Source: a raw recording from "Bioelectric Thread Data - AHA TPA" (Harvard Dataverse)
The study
The authors make fibrin threads seeded with human iPSC-derived cardiomyocytes (WTC-GCaMP6f line), meant to carry excitation between pieces of heart tissue. The collection includes optical mapping and separate microscope videos of threads in culture.

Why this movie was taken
It is one of a set of calcium videos of threads seeded with purified or unpurified cardiomyocytes, at different days after seeding. Here the cardiomyocytes are purified (plus 5% cardiac fibroblasts in the study's protocol), at day 5. No stimulation is recorded; use of a contraction blocker is not recorded. Top: green channel (GCaMP6f) in grey; brighter means more calcium or more cells. Bottom: same field as smoothed dF/F against each pixel's 10th percentile, damped in dim areas. This is qualitative: the consumer camera is non-linear and motion is not corrected, so movement can alter the signal and whole-field shifts may be stage or camera shake. Whole recording, 194 frames, 66.7 ms apart (pairs averaged), 0-12.88 s. Shrunk from 1920x1080; fixed contrast, gamma 0.7. Scale unknown; magnification differs between movies.

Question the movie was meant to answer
What does the calcium signal do over time and along a thread of purified cardiomyocytes at day 5, without recorded stimulation?

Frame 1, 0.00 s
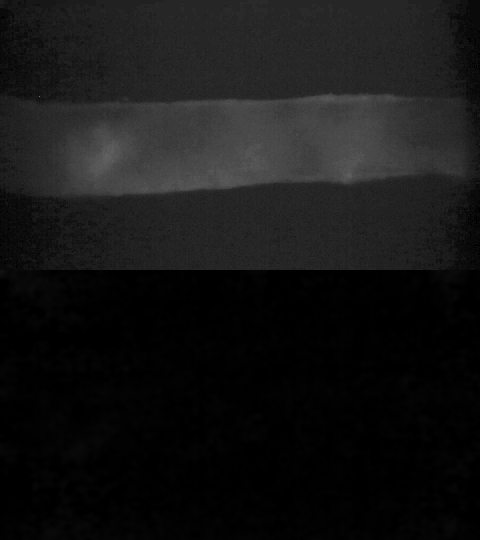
This thread is a fibrin cable seeded with purified human iPSC-derived cardiomyocytes and, by the study's protocol, about 5% cardiac fibroblasts, meant to act as a living wire between pieces of heart tissue. In cardiomyocytes generally, an action potential opens L-type calcium channels, the entering calcium triggers more release from the sarcoplasmic reticulum through ryanodine receptors, and SERCA and the sodium-calcium exchanger then clear it. Gap junctions pass the depolarisation on to neighbouring cells. iPSC-derived cells are immature and often fire on their own, so an unstimulated thread could beat. The recording asks whether these cells, five days after seeding, fire spontaneously and whether they do so together along the thread.

The cells are now at or near their calcium minimum, probably in diastole between beats: dF/F is close to zero along the whole visible thread. GCaMP6f still glows dimly at rest, so the thread stands out from its surroundings. Brighter patches near one end of the visible segment and along the margins probably mark denser or thicker cell layers, though higher resting calcium cannot be excluded. One frame cannot distinguish a pause between beats from a silent thread, nor show that the cells are coupled.

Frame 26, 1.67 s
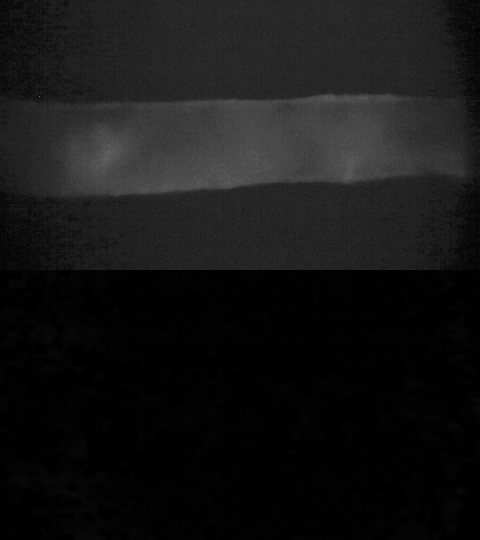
The cardiomyocytes stayed at their calcium minimum for the whole 1.67 s: dF/F remains near zero along the visible thread, with no rise at any one site that could have been a wave starting. Calcium transients in iPSC-derived cardiomyocytes usually last several hundred milliseconds or more and GCaMP6f decays quickly enough to follow them, so a thread-wide beat is unlikely to have been missed. The margins also hold their position, so there is no visible twitch to suggest contraction with a poorly detected calcium signal.

One small point just outside one margin behaves differently. It is faintly bright when the recording opens and fades into the background by about 0.5-0.7 s, as if a single cell or small cluster were finishing a calcium rise of its own while the thread rests.

The thread is therefore either in a long diastole, with any regular rhythm slower than about 36 beats per minute, or not firing. Either would fit cells whose pacemaker currents bring the membrane to threshold only slowly or not at all. Small transients in a few deep cells could still be lost in the blur, and a silent interval says nothing about coupling or whether the cells could be excited by a stimulus.

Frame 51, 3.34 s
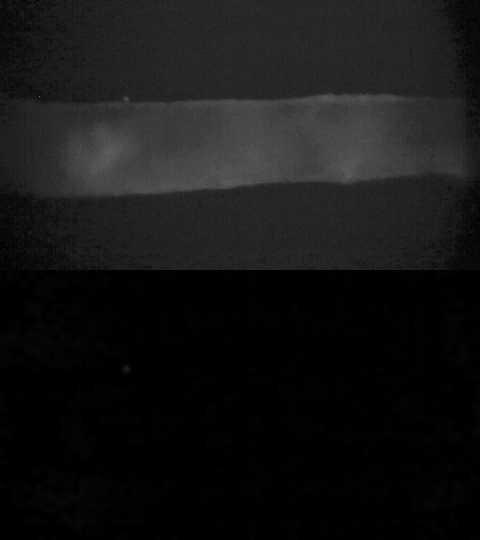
A single small site just outside the thread's margin, probably one cell or a small cluster, has raised its calcium while the rest of the thread stays at rest. It begins to rise at about 2.6 s, is clear by 2.8 s and brightens in place through 3.34 s. It is the same site that was fading when the recording opened, so it switches on and off repeatedly, which favours a living cell over a particle drifting into focus. A climb lasting about 0.7 s or more is slow for an action-potential-driven transient, which in cardiomyocytes usually peaks within a few hundred milliseconds, so slow store release fits better.

The neighbouring cells show no dF/F rise, so whatever happened there has not excited the thread. The site sits just beyond the edge, so it may be poorly coupled; even a coupled cell may supply too little current to bring many resting neighbours to threshold. With no thread-wide beat in 3.34 s, any regular rhythm would be slower than about 18 beats per minute.

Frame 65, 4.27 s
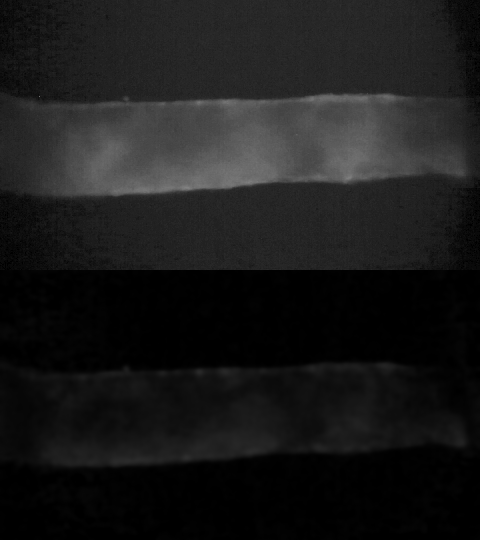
The cardiomyocytes have fired together, so the thread was in a long diastole rather than silent. They are still at rest at 4.14 s, show a first faint rise at 4.20 s, and by 4.27 s GCaMP6f has brightened along the whole visible thread while the surroundings stay dark. A rise this fast fits action potentials opening L-type channels and triggering sarcoplasmic reticulum release. A lamp or exposure change would have brightened the background too, and the margins move too little for motion to explain it.

After more than 4 s of quiet, independent pacemakers would hardly coincide within one 67-ms frame, so the cells are probably gap-junction coupled and a fast wave crossed the field. Its origin and direction are not resolved. The uneven dF/F probably reflects cell density, depth and resting brightness as well as calcium.

The marginal site climbed slowly, levelled off at about 3.7-4.0 s and was already dimming when the beat began, without ever spreading or surging beforehand, making it an unlikely trigger. With no stimulus recorded, the beat is probably spontaneous.

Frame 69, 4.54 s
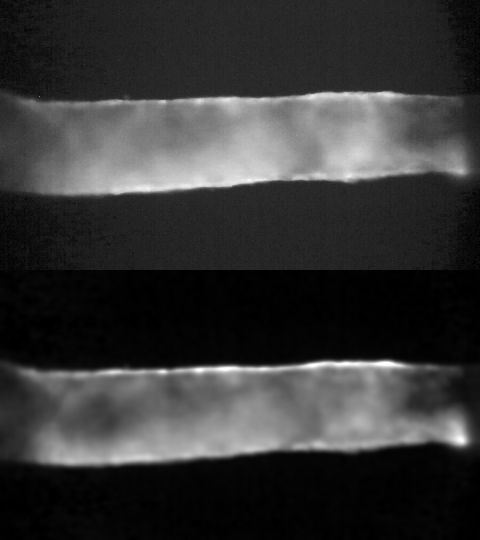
The cardiomyocytes are still filling with calcium: GCaMP6f brightens in every frame through 4.54 s. The gain per frame has begun to shrink, but the cells are still gaining strongly, so no peak can be placed yet. The rise has lasted about 0.3-0.4 s, slower than GCaMP6f's own response. That would fit immature iPSC-derived cells, which generally lack T-tubules, so calcium spreads inward from release sites near the surface (PMC10060306); cool medium could also slow it. All regions climb in step with no travelling front, supporting coupled, near-simultaneous excitation.

The thread shifts sideways by about 2% of its width during the rise, both margins together, consistent with a twitch, although stage movement is possible. The shift may exaggerate dF/F along the leading margin.

The patch near one end that was bright at rest rises proportionally less than its neighbours, so it may hold cells with high resting calcium or unresponsive, autofluorescent material rather than simply more cells, though camera compression could contribute. The small marginal site shows no surge and keeps fading through the upstroke, supporting poor coupling.

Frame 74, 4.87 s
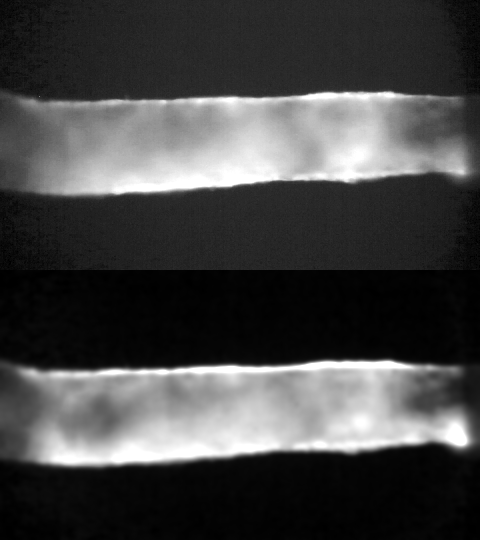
The cardiomyocytes are still gaining calcium about 0.65-0.7 s after the beat began. GCaMP6f keeps brightening along the whole segment through 4.87 s with no sign of decay, though each gain is smaller than the last, so calcium entry and release still outpace removal by a narrowing margin. The margins reached their furthest shift at about 4.6-4.7 s and now barely move, so a twitch cannot explain this gain.

GCaMP6f lag alone is too short to account for such a long climb. A prolonged action potential with sustained L-type entry, slow sarcoplasmic reticulum release and weak SERCA uptake could each contribute, as could cool medium. Cells firing at different times through the thread's depth would also stretch the summed signal.

The dF/F pattern intensifies in place, with no front travelling along the thread, so neighbouring regions remain in step. The resting-bright patch still rises less but does rise, making wholly unresponsive material less likely, although light from overlying cells could contribute.

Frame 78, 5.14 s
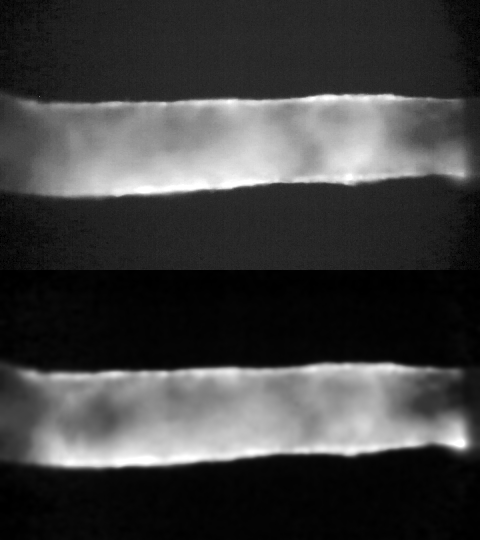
The cardiomyocytes have passed their calcium peak and begun to clear calcium. The signal peaks at 4.94 s, then falls in each frame through 5.14 s, so removal now exceeds entry and release. Probably the membrane is repolarising and closing L-type channels while SERCA refills the sarcoplasmic reticulum and the sodium-calcium exchanger expels calcium. The peak came about 0.75 s after the beat began, and because GCaMP6f lags calcium, the cells' own fall may have started slightly earlier.

Most of the segment still holds about 83-86% of its own peak, but the end opposite the resting-bright patch turned over about one frame earlier and is already down to about 70%. So the cells rose in step but do not all recover at the same pace. That end may have a shorter action potential or stronger calcium removal.

Both margins have moved back about to their resting position, consistent with the twitch relaxing, although stage movement remains possible. This shift probably exaggerates the dimming along one margin, but the thread's interior dims too, so motion alone cannot explain the decline.

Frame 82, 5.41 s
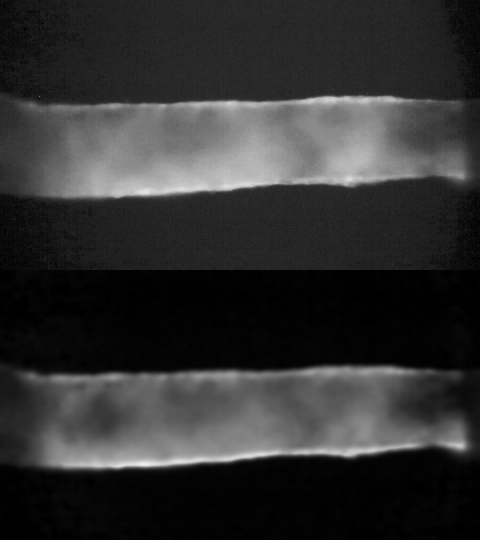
The cardiomyocytes are well into clearing calcium: dF/F falls in every frame through 5.41 s, about 0.5 s after the peak, yet the thread as a whole keeps about half its peak signal. The decline is steady, with no shoulder or rebound suggesting a second release or an early extra beat. SERCA and the sodium-calcium exchanger are probably doing most of the removal. GCaMP6f unbinds within tens of milliseconds in the test tube at 37 °C (PMC5138832), so it cannot account for most of this decline. The signal has been raised for about 1.2 s, long enough to suggest a prolonged action potential, slow calcium handling or cool medium.

Recovery differs along the thread. The end opposite the resting-bright patch is down to about 37% of its own peak, the middle to about 52%, and the patch still holds about 58%. Because all of them rose nearly together, this points to local differences in repolarisation or calcium removal rather than to a delayed wave.

The whole segment has now moved past its resting position to the other side. A simple twitch would only return, so other stretches of the thread may be pulling at different times, or the thread recoils. This offset probably explains why one margin holds its dF/F longer than the opposite one.

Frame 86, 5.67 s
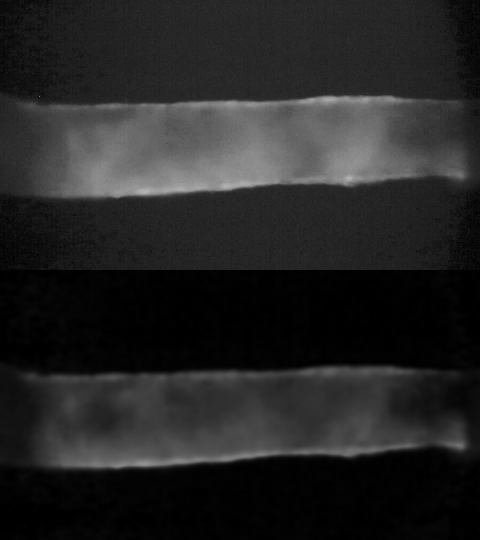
The cardiomyocytes have removed much of their remaining calcium: by 5.67 s the signal is a little over half its 5.41 s level, about 30% of its peak, some 1.5 s after the beat began. The steps down become smaller, as expected when SERCA and the sodium-calcium exchanger slow as calcium falls. The camera's non-linear response prevents a reliable decay constant.

The margins are almost still, so this dimming reflects calcium clearance rather than movement. They are not yet at rest, however: the segment paused at about 5.5 s at its furthest point beyond the resting position, by about 1-2% of its width, and has only just begun to return. The excess signal on one margin therefore probably comes from this offset rather than from slower clearance.

The regional difference persists, with the end opposite the resting-bright patch near 20% of its peak, the middle near 28% and the patch near 37%. No rebound appears, so nothing here suggests an early extra beat.

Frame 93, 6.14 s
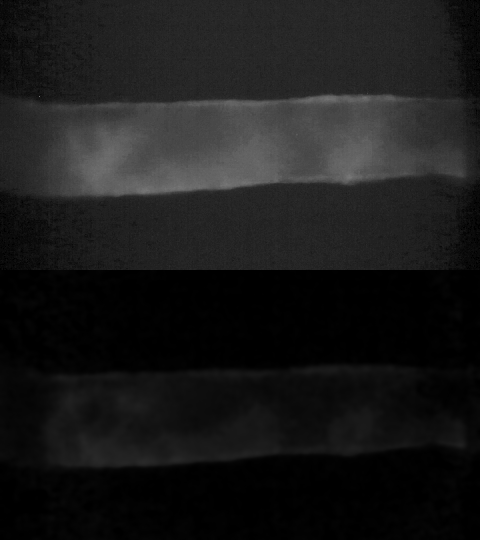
The cardiomyocytes have cleared most of the beat's calcium and are approaching diastole. By 6.14 s the signal is down to about a tenth of its peak, about 1.9 s after the beat began and 1.2 s after its peak. The last steps down are the smallest, as expected when SERCA and the sodium-calcium exchanger have less calcium left to remove.

Both margins have come back nearly to their resting position, and the margin that stayed brighter has lost nearly all its excess with them. This favours a position offset over a larger transient there, and shows that mechanical recovery was still under way after 5.67 s.

The cells around the resting-bright patch are behind the others: they keep about 16% of their peak, against about 8% in parts of the middle with the same resting brightness. Equal resting brightness makes camera compression a poor explanation, so calcium is probably removed more slowly there, although light from deeper, slower cells could contribute. No new rise appears, so no early extra beat has followed.

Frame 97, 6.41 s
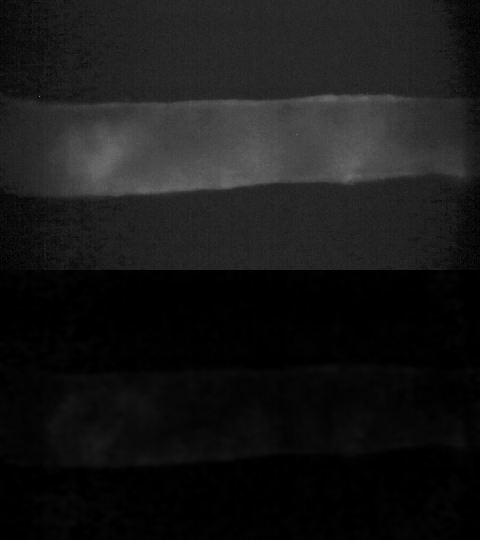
The cardiomyocytes are almost back at their diastolic calcium level. By 6.41 s, about 2.2 s after the beat began, the signal along most of the thread is only about 3% of its peak above rest. It is still falling, but slowly, as expected when SERCA and the sodium-calcium exchanger have little excess calcium left to remove.

The cells around the resting-bright patch still hold about 10% of their own peak, roughly three times as much as equally bright regions in the middle. The gap has widened in relative terms since 6.14 s, which supports slower calcium removal there rather than a display effect. The margins barely move, so little mechanical recovery is left.

No new rise appears. Because the cells were quiet for more than 4.1 s before this beat, a regular rhythm would put the next one no earlier than about 8.3 s, so the current silence does not yet indicate failed pacemaking.

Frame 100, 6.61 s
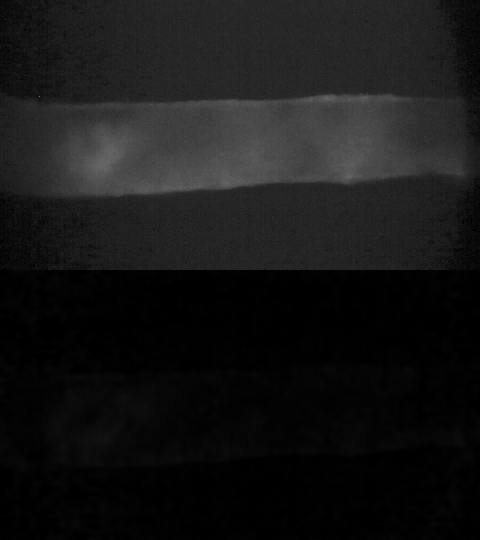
The cardiomyocytes have nearly completed calcium clearance and are re-entering diastole. By 6.61 s, about 2.4 s after the beat began, most of the thread is within about 2% of its peak from rest. The signal still eases down slightly from 6.41 s, and the margins stay almost still, so this last fall is calcium leaving the cytosol rather than movement. Rise and decay together have taken more than 2 s, long for a single beat, which fits slow calcium handling or cool medium.

The last trace lingers within and around the resting-bright patch near one end, at about 6-7% of that region's peak. It declines smoothly frame after frame, so it is not flicker, and equally bright regions elsewhere do not show it. Slower SERCA or exchanger activity there is a likely cause, with deeper cells adding blurred light as an alternative.

No region shows a new rise. The cells have probably repolarised and could be excitable again, but without a stimulus or second beat the movie does not test that.

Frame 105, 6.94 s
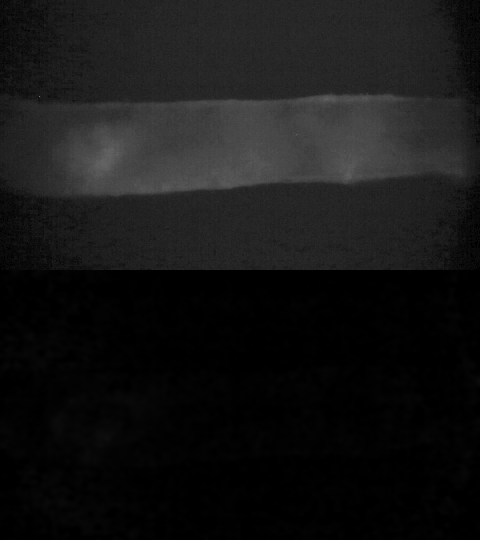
The cardiomyocytes along most of the thread are back in diastole. By 6.94 s, about 2.7 s after the beat began, the middle of the segment is within 1% of its peak from rest, and dF/F there is no larger than the fluctuations in the cell-free surroundings. SERCA and the sodium-calcium exchanger have probably brought cytosolic calcium to a level where removal balances resting leak.

A trace of about 3% of the local peak still lingers around the resting-bright patch, roughly half its 6.61 s level. Cells there therefore show no sustained calcium overload, but they do reach rest later than the equally bright cells in the middle, as they have lagged throughout this decline.

The margins hold nearly still and no site shows a new rise, so there is no sign of an afterbeat or of a local trigger building. This quiet is still shorter than the pause before the beat and says nothing yet about rhythm.

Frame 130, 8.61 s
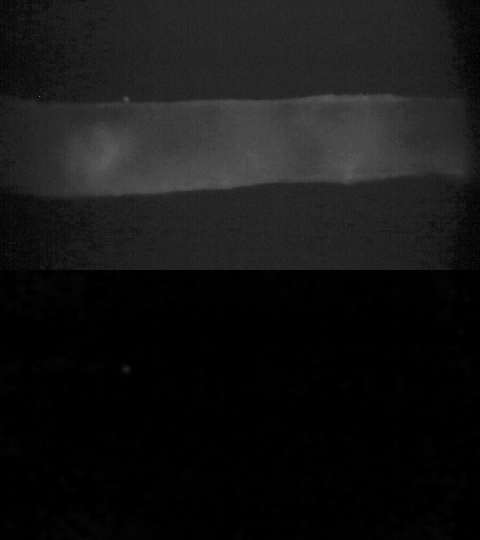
The cardiomyocytes have completed recovery and remain in diastole, while one small site just outside the margin has raised its calcium again. The last trace around the resting-bright patch fades into the background by about 7.5 s, so cells there reach rest too. The rest of the thread then stays quiet; about 4.4 s after the beat's onset, any regular rhythm must be slower than about 14 beats per minute.

The marginal site, in the same place as before, starts to rise at about 7.6-7.7 s, is clear by 8.08 s and is levelling off by 8.61 s, roughly 5 s after its earlier rise began. It was also fading when the recording opened, about 5 s before the comparable stage of the rise that preceded the beat, so it appears to cycle with a period near 5 s. Going fully dark in between, it looks like a living cell with slow, repeating store release rather than a drifting particle or a cell steadily leaking calcium. It could be a poorly coupled cardiomyocyte or a residual non-myocyte from the same line.

Its neighbours again do not respond. Since its earlier rise preceded the beat by over a second, a second beat at a similar delay would reopen the question of a link.

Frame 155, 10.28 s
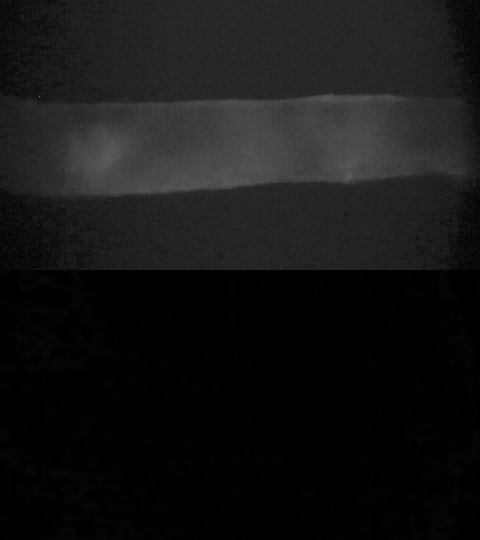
The small marginal site has finished another calcium rise without a beat following. It stays bright in place until about 9.1 s, then dims steadily and is lost in the background by about 10.2 s. The whole rise and fall lasts about 2.6 s, in the same place and with no spread. Recovery this complete supports a living cell that releases and re-stores calcium slowly, rather than a damaged cell filling with it, although the cell type remains unknown.

The earlier rise began about 1.6 s before the beat, so a similar delay would have put another beat near 9.2-9.3 s. The thread had been resting for about 2 s by then, yet no region responds, which weakens the idea of this site as a trigger.

The other cardiomyocytes remain in diastole about 6 s after the beat began, with no visible twitch. Any regular rhythm is therefore slower than about 10 beats per minute, and sporadic firing is equally possible.

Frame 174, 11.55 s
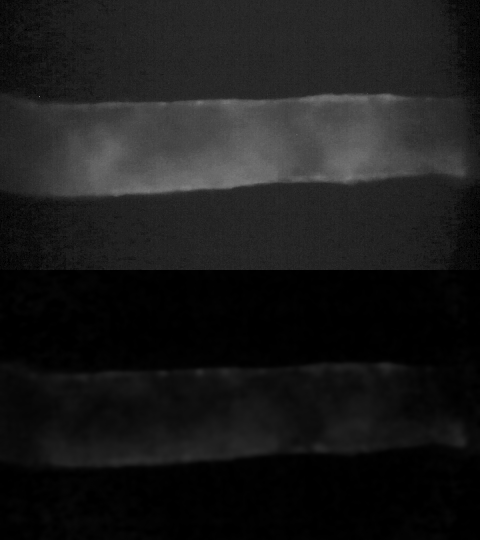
The cardiomyocytes have fired a second time, so the thread beats repeatedly rather than having discharged once. They are still at rest at 11.41 s, show the first faint rise at 11.48 s, and by 11.55 s dF/F has risen along the whole visible segment while the surroundings stay dark. Such a fast, widespread rise again points to action potentials spreading through gap-junction-coupled cells and triggering calcium entry and store release; no origin or direction is resolved.

About 7.3 s separates the two onsets, equivalent to roughly 8 beats per minute. That fits the quiet at the start, but one interval cannot prove a regular rhythm. Weak pacemaker currents could bring the membrane to threshold this slowly, and no site shows a calcium rise just beforehand to reveal the pacemaker.

The marginal site's latest rise began about 3.8 s before this beat, against about 1.6 s for the one before the first beat, and had faded by about 10.2 s. Its cycle of about 5 s also differs from the thread's 7.3 s, which further weakens it as a trigger. The resting-bright patch again rises proportionally less than its neighbours.

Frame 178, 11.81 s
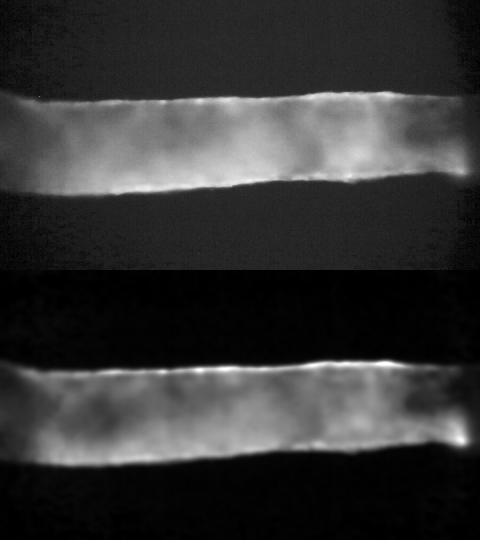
The cardiomyocytes are loading calcium for the second beat much as they did for the first. GCaMP6f brightens in every frame through 11.81 s, about 0.3-0.5 s after onset, with no plateau yet, so L-type entry and sarcoplasmic reticulum release still outpace removal. The slow climb has now recurred, suggesting a property of these cells or their conditions, such as few T-tubules or cool medium, rather than a one-off. The pattern again intensifies in place with no travelling front, so excitation probably crosses the coupled cells faster than these frames resolve.

Both margins shift slightly toward the same side as calcium rises. This movement with a second beat makes a twitch likelier than chance stage drift, and suggests that excitation is driving contraction. It probably exaggerates dF/F along the leading margin.

The resting-bright patch lags again, a stable local difference. A corner at the opposite end of the visible segment shows one of the strongest rises, perhaps from well-loaded cells, though movement may contribute.

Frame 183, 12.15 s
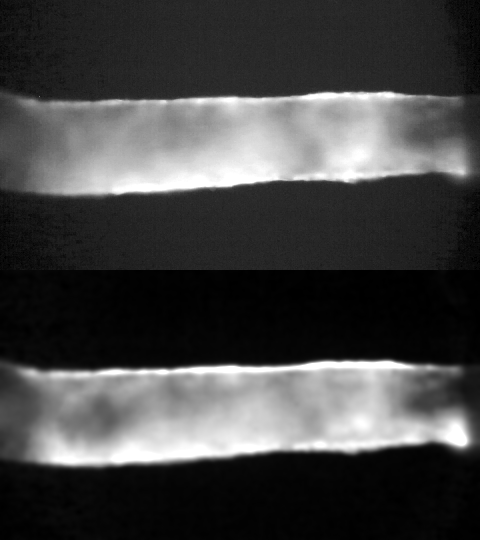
The cardiomyocytes are still loading calcium about 0.6-0.8 s after the second beat began. GCaMP6f brightens in every frame through 12.15 s, with no fall anywhere along the visible segment, so entry and release still outpace removal. The climb has now lasted about as long as in the first beat, which supports slow calcium handling as a repeatable property of these cells or their conditions. The latest gains look smaller, as expected if L-type entry is waning and SERCA uptake is catching up, but the brightest areas are near the display's limit, so the peak cannot be called yet.

The margins now barely move, so the gain across the interior is calcium rather than a twitch; any shortening came mostly earlier in the rise.

All regions brighten in place and in step, again consistent with coupled cells. The resting-bright patch trails but rises too, and the corner at the opposite end remains among the strongest responders even without visible movement, which favours a genuinely larger local transient.

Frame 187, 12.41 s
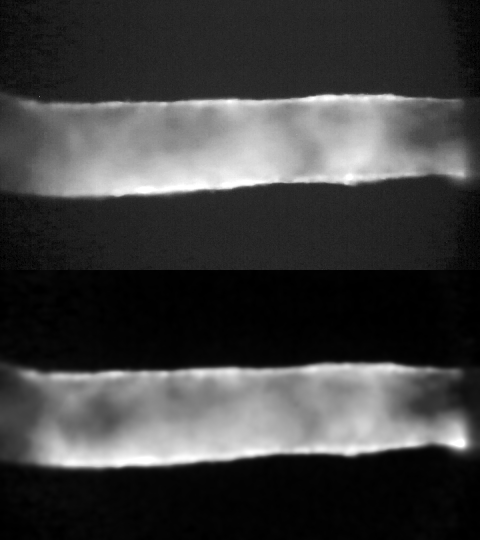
The cardiomyocytes have passed the peak of the second beat and begun clearing calcium. dF/F levels off at about 12.15-12.21 s, then falls in each frame through 12.41 s, so removal by SERCA and the sodium-calcium exchanger now probably exceeds L-type entry and store release. The peak came about 0.75 s after onset, the same as in the first beat, so both beats share one slow time course.

The regional order of recovery also repeats. The end opposite the resting-bright patch peaks about one frame earlier than the rest and is already down to about 71% of its peak, while the middle holds about 84% and the patch about 87%. A difference that recurs so closely is a stable property of the local cells, such as a shorter action potential or stronger calcium removal at that end, rather than chance. The strongly responding corner there is still bright because its rise was larger.

Both margins have moved back through about their resting position, as they did after the first peak. Movement tied to calcium in both beats makes a contraction cycle likelier than stage drift, though it probably exaggerates the dimming along one margin.

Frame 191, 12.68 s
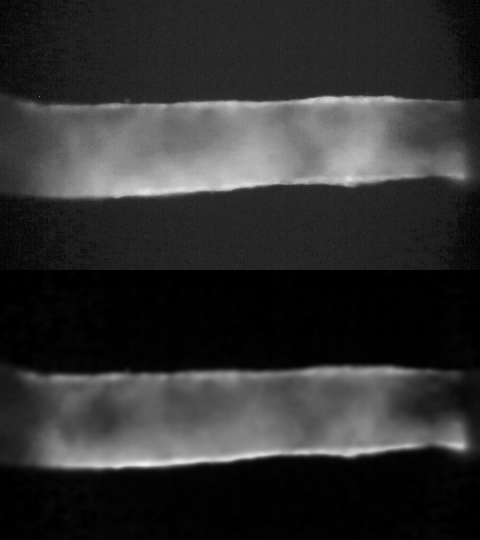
The cardiomyocytes keep clearing calcium from the second beat. dF/F falls in every frame through 12.68 s, about 0.5 s after the peak, but remains well above rest. No shoulder or rebound suggests an extra release. The first beat looked almost identical at this stage, so slow removal by SERCA and the sodium-calcium exchanger is probably a repeatable property of these cells or conditions. Recovery is again uneven, with the end opposite the resting-bright patch down to about 38% of its peak, the middle to about 52% and the patch to about 58%.

The segment has again passed its resting position to the far side, as it did after the first beat. Movement that repeats beat for beat belongs to the tissue rather than to a drifting stage, and its offset explains why one margin again keeps its dF/F longer.

The independent marginal site is starting a further calcium rise. It becomes discernible just outside the opposite margin from about 12.5 s and is clearly bright by 12.68 s. At the same stage of the first beat, with the thread in the same position, only a faint trace was visible there, so the retreating margin is not simply uncovering it. This rise comes roughly 5 s after the previous one, while the thread is relaxing, so the site keeps its own timing.

